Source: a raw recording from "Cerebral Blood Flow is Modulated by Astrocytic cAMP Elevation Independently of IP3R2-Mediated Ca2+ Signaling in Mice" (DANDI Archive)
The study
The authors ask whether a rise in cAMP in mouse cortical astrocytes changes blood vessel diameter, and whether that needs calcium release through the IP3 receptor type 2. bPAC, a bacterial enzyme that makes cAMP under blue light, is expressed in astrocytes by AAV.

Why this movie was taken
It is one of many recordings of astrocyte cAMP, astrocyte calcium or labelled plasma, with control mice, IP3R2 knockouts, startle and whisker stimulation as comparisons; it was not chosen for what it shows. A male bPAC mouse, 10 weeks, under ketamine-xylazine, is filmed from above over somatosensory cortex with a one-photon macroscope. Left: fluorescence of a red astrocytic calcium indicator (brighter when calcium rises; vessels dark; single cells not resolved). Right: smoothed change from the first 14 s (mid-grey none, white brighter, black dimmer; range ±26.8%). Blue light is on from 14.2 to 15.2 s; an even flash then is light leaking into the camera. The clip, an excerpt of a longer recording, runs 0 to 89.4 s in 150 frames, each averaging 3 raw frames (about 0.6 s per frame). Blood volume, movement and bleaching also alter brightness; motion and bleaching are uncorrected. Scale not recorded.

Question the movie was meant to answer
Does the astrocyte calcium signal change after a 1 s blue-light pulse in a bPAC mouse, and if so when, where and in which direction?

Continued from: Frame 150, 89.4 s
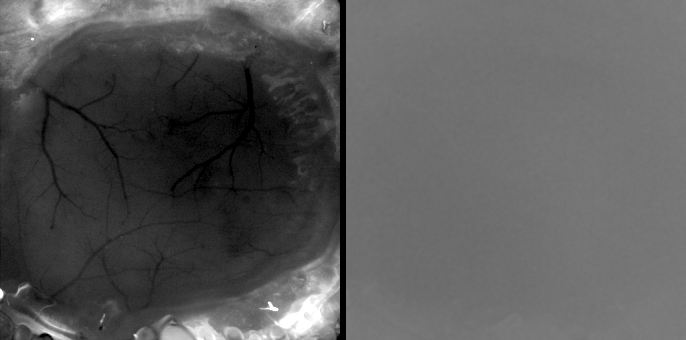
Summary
Astrocytes tile the cortex and wrap its vessels. bPAC lets blue light make cAMP inside them, bypassing receptors, while the indicator reports their pooled calcium. Calcium was steady, within about half a percent, until 13.8 s. During the pulse (14.2 to 15.2 s) leaked light covered most of the response, though by 15.0 s the cortex probably held 2 to 3 points more than the leak explains. At 15.6 s, with the light off, the responding side was about 11% above baseline and the side around the large, dim vessel tree about 5%. Calcium rose further across the whole exposed cortex and peaked near 17.4 s, about 3 s after onset, at 29 to 30% where strongest and about 12% on the dim side. It halved by about 21.6 s, probably as pumps outpaced release or entry, and four-fifths was gone by 28.8 s. A small residue faded until about 55 s; the signal then slid to 3 to 4% below baseline on the responding side and 2% on the dim side by 89.4 s, most likely largely through bleaching or drift. No sharp front or second transient appeared, but the centre rose and fell before the edges. cAMP was not measured. The larger responding-side surface vessels kept their width to within about 2%.

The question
Yes, within limits. The signal changed upward: one broad transient followed the pulse. The cleanest evidence is its growth after the light ended, from 15.6 to 17.4 s, which leaked light cannot explain. The main decline runs from 18 to 28.8 s. The response involved the whole exposed cortex, strongest away from the large, dim vessel tree and longest at the edges. A control mouse given a 3 s blue pulse returned to within 1% of baseline as soon as the light stopped, and indicator photoactivation decays in under a second for R-GECO1 (PMC3586699), so a light artefact is unlikely. Further 1 s pulses, in this mouse in another recording and in a second bPAC mouse, gave the same kind of transient, larger. These are single animals, and IP3R2 dependence is untested. The control also ended about 4% below baseline at its centre, so the late dip is not convincing evidence of calcium below rest.

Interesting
1. The centre of the exposed cortex reached half its peak by 15.6 s and half-recovered by about 20.8 s; the edges on all sides ran up to about a second later. Another recording of this mouse shows the same order, and a second mouse also recovers first near the centre. A blue beam brightest in the middle, giving faster cAMP, would explain it; slow outward spread between cells, or scattered light, could contribute. The order is clear, its cause a guess. Mapping the blue light, and small-spot or off-centre illumination, would test this.

2. Calcium fell within seconds, although bPAC's activity outlasts its light with a time constant of about 10 s (PMC8522238), and Gs-coupled receptors are generally reported not to raise astrocyte calcium at all (PMC10083367). Release might desensitise, stores might empty, or cAMP might fall quickly. The transient is clear; its mechanism is a guess. Imaging a cAMP sensor alongside calcium, with paired pulses at different intervals and PDE or SERCA inhibitors, would separate these.

3. The same mouse gave a peak near 30% here but above 60% after another 1 s pulse, with similar timing. Recording order, indicator brightness, stores or bPAC state could differ; I am sure of the difference, not its cause. Repeated pulses at known intervals would test it. Neither transient clearly widened the measurable surface vessels. The large, dim tree's broader look at 89.4 s comes from its darkest parts reaching black in the display, so its calibre is not known; labelled plasma would settle it.

